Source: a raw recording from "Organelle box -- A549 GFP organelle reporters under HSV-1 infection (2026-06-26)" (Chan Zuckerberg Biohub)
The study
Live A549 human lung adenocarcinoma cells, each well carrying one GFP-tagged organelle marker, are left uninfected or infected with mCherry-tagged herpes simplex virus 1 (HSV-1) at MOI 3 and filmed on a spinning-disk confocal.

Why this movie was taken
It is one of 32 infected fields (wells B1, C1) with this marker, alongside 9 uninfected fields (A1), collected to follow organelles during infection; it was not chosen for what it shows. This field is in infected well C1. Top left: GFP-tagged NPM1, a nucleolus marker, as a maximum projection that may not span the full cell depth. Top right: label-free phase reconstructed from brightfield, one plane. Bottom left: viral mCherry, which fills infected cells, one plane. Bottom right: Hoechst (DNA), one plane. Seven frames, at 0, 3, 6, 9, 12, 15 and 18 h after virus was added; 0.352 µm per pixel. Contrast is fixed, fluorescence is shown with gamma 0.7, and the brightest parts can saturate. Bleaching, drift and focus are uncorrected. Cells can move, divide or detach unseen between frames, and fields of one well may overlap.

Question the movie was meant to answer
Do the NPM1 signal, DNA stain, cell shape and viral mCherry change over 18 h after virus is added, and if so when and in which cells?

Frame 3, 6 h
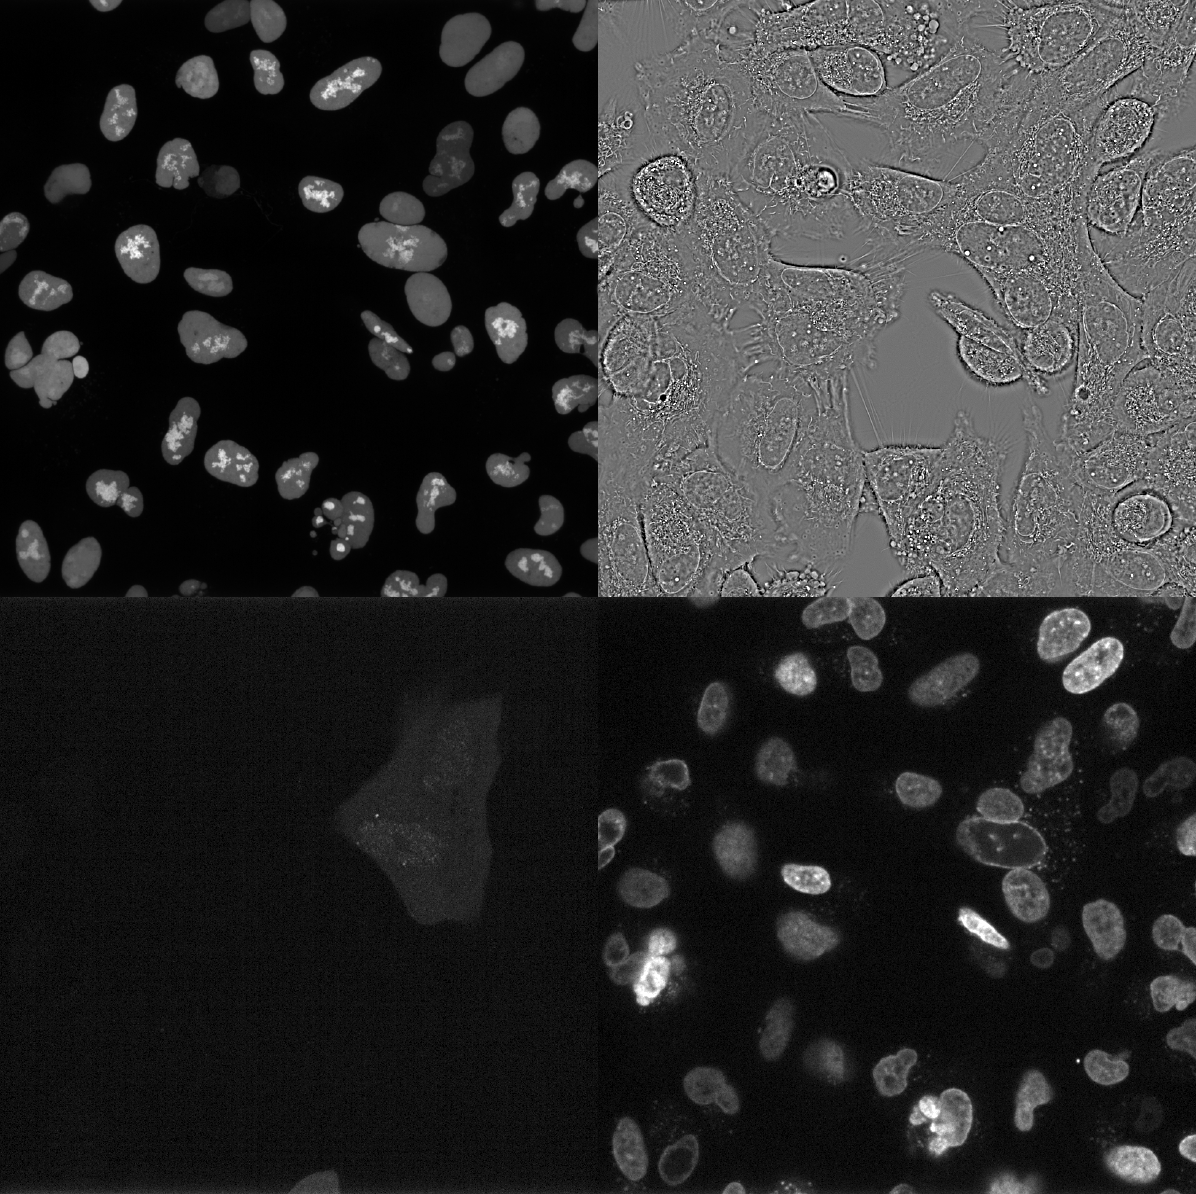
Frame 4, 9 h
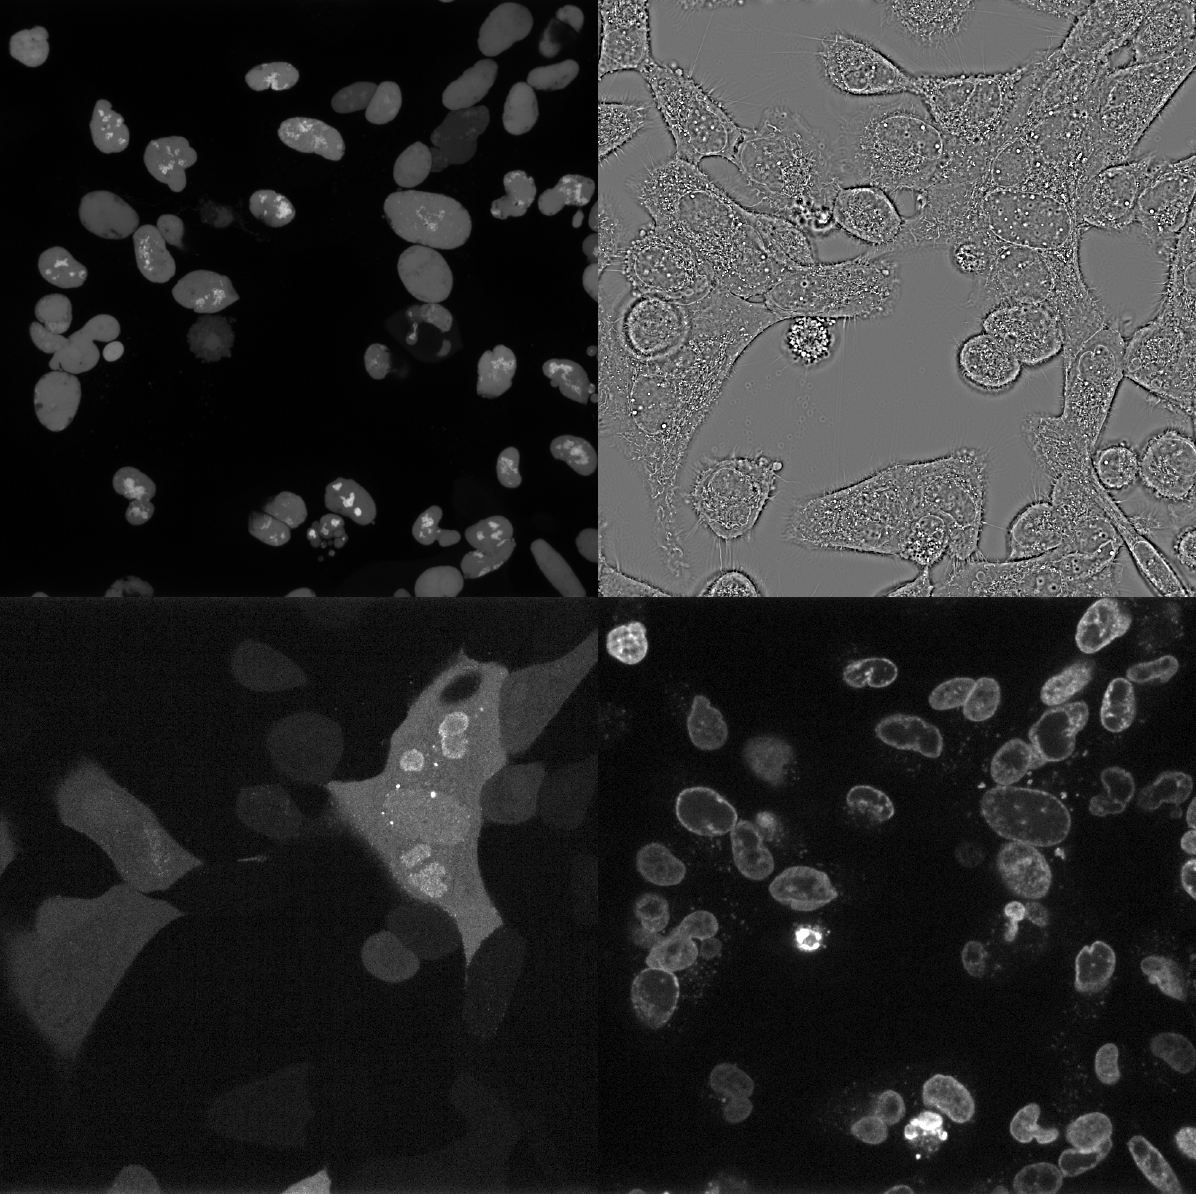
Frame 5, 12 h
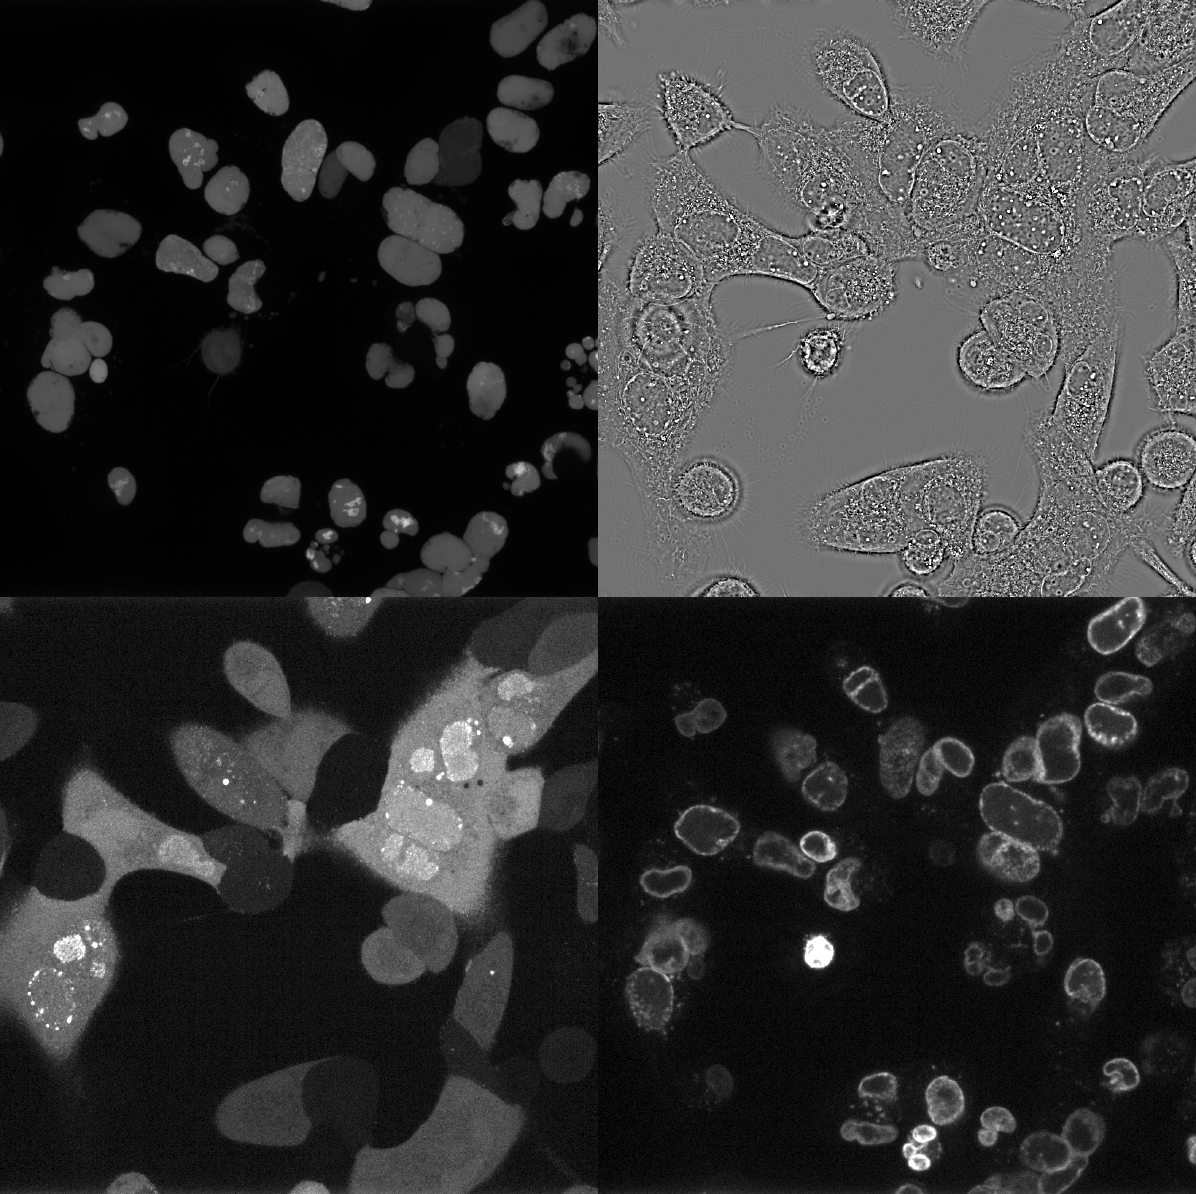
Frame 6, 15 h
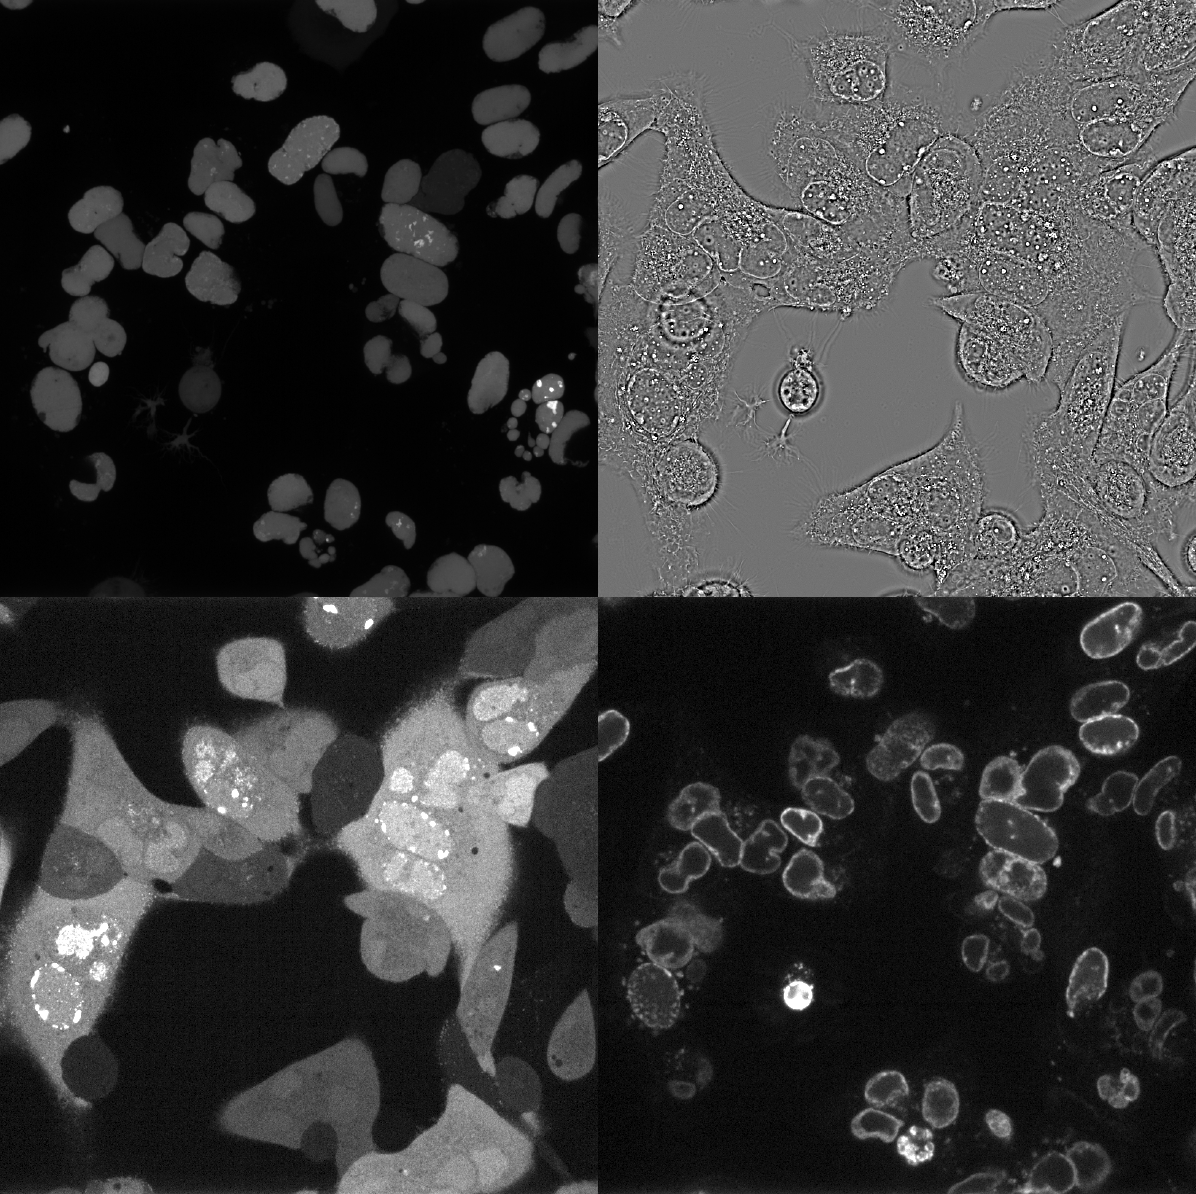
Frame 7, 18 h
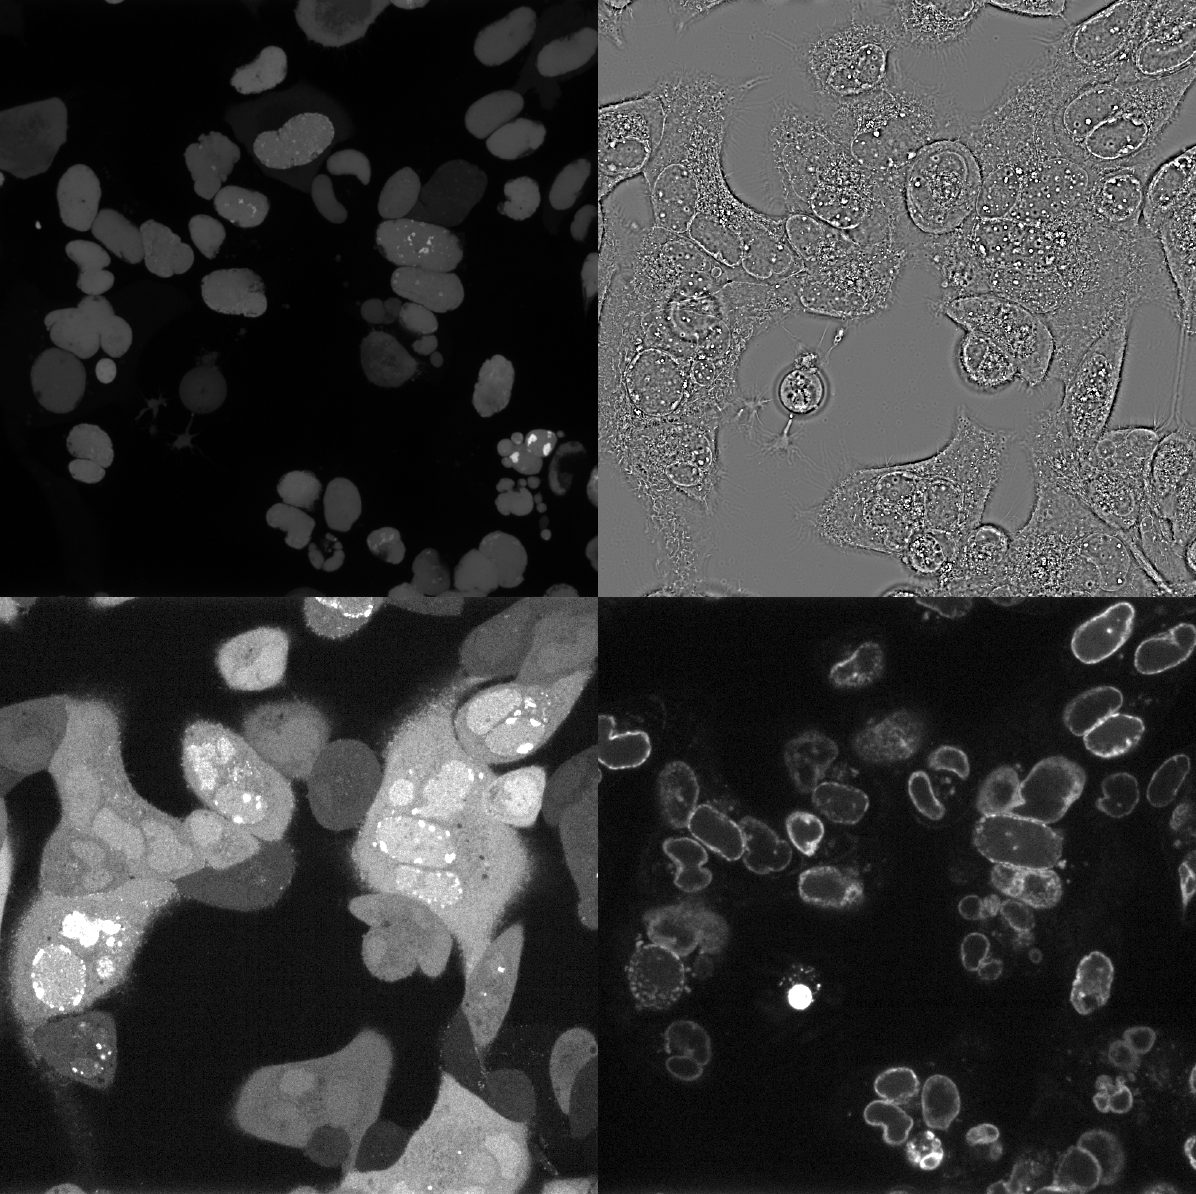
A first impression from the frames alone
Nucleolar NPM1 fades to specks, then returns as bright clumps in a late-infected nucleus while mCherry puncta grow around it. This nucleus has a lacy central nucleolus at 6 h, a thinner remnant at 9 h, only specks at 12 h, and bright NPM1 clumps again at 15 and 18 h. Over 12-15 h most other nuclei lose nucleolar contrast, so it runs against the field. NPM1 dispersal is usually treated as one-way in HSV-1 infection. NPM1 could recondense on leftover nucleolar RNA, viral RNA or viral protein, or the clumps could have moved out of and back into the imaged depth. The projection may not span the whole nucleus.

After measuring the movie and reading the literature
Nucleolar protein clumps vanish, then reappear in place
In one very large nucleus of a herpes-infected cell, the last visible clumps of the nucleolar protein NPM1 are missing at 12 hours and back, brighter and in nearly the same places, at 15 and 18 hours; whether they dissolved or only left the imaged depth is not settled.

The test that would decide this, the 3D GFP stack at 12 h, could not be run, and a mass-balance check came out mildly against true re-condensation. The claim below therefore covers what is seen in one nucleus.

HSV-1 normally breaks up the nucleolus: NPM1 (B23) spreads through the nucleus, a step that involves viral UL24 and in fixed HeLa cells comes after 8-14 h. In all four infected movies opened, nucleolar contrast falls, while the uninfected field measured stays high.

One nucleus runs against the trend. The largest nucleus in the first mCherry-positive syncytium holds 15.5% of its GFP in clumps at 6 h, 3.4% at 9 h, 0.3% at 12 h, then 7.6% and 7.0% at 15 and 18 h. It is the same nucleus throughout, with one Hoechst ring and two lasting Hoechst foci. Its brightness declines smoothly and nothing saturates at 12 h. It is the only one of 21 linked nuclei to gain comparably from 12 to 15 h. The clumps return where they lay at 9 h (overlap 0.52 and 0.47 by two registrations).

Two readings fit. NPM1 may have dissolved and re-condensed on a lasting scaffold, or the clumps may have slipped out of the projected depth at 12 h; the maximum projection could have produced the effect. For real loss, small specks at 15 h match those at 12 h (18; null at most 15) as well as they match 18 h, so part of the same layer was imaged, and the clump sites there are almost empty (1.06 against 1.03 around them). For depth, the nucleoplasm did not fall more than elsewhere as the clumps returned (0.886 against 0.889), while projected GFP rose relative to the field. Speck overlap near the clumps is not separately shown, 9 h specks do not match 12 h, and a furrow crosses the clump site. I put re-condensation at 48% and depth at 45%.

The reversal did not repeat: 0 of 64 clump-bearing tracks in three other infected movies, 0 of 114 in two controls. Weaker late NPM1 foci appeared in several other infected nuclei but are not the same event. What would seed the clumps is untested; mCherry puncta do not visibly coincide with them.

The record has no paper. The nearest opened work is PMC2885023, fixed-cell dispersal. No passage I read reports a return, and nine searches cannot prove absence.

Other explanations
1. Clumps persisted but lay outside the projected depth at 12 h (about 45%). For: same places before and after; the projection may not span the cell; projected GFP rises relative to the field as clumps return, without extra nucleoplasmic loss; a furrow crosses the clump site at 12 h; GFP gaps at the Hoechst foci are deeper at 12 h (0.78-0.83 of the median against 0.90-0.93 at 15 h, though 0.76 at 18 h); near the clumps only 4 of 10 specks match, so overlap there is not separately shown, although the 15-18 h control also gives 4 of 10. Against: speck matching and no haze at the sites; full outline and smooth median; 0 dips in 114 uninfected tracks, although uninfected nucleoli are larger and harder to lose.
2. A new viral RNA or protein body at a different place (about 5%). Against: same positions as the 9 h remnant; no visible mCherry overlap. No viral body is labelled, and mCherry is one plane.
3. Overlapping nucleus, identity swap, bleaching, saturation or focus error (about 2%). Against: one Hoechst ring with persistent foci, and the field-wide checks.

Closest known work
Nearest: PMC2885023 (opened at passages): fixed HSV-1-infected HeLa cells; B23/NPM1 little affected until after 8-14 h and no longer in discrete centres by 24 h, citing Calle et al. 2008. Same: late NPM1 dispersal. Differs: fixed populations, no return in the passages read. Left as new: only the possible return in a single followed nucleus.
PMC3019417 (opened): abstract on UL24-dependent redistribution of B23. Same: dispersal. Differs: no time-lapse or reversal.
PMC9412354 (opened at passages): KSHV lytic reactivation; NPM1 in marginal nucleolar structures or diffuse. Same: leftover NPM1 structures late in lytic infection. Differs: KSHV, no return in single cells in the passages read.
PMC10535440 (opened at passages): UL24 localisation and nucleolin dispersal, fixed at 9 and 18 h. No reversal in the passages read.
PMC7948757 (opened at passages): live HSV-1 reporter stages; passages returned do not treat nucleoli.
PMC11448090 (not opened, abstract only): adenovirus protein VII and NPM1 in ViPR bodies; a lead for virus-linked NPM1 condensation in another virus.

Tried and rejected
A frame-wide focus, bleaching or saturation fault at 12 h: rejected. A second dip in the main movie near (582,439) at 9 h: by eye a mislinked nucleus at the image border. Nuclei at (203,230) in the main movie and (481,162) in field_C_1_1 seemed to lose and regain small clumps; changes weaker, not counted, and they could equally be depth effects. Speck correlation by rigid shift was not informative, and a first speck matching failed its own 15-18 h control; both discarded. Fixed-threshold matching passes that control for 12-15 h but not for 9-12 h. Mass balance did not support re-condensation; its 15-18 h target link failed. In a check the neighbour's mask at 15 h merged with other objects and was not used. The other 28 infected fields could not be tested.

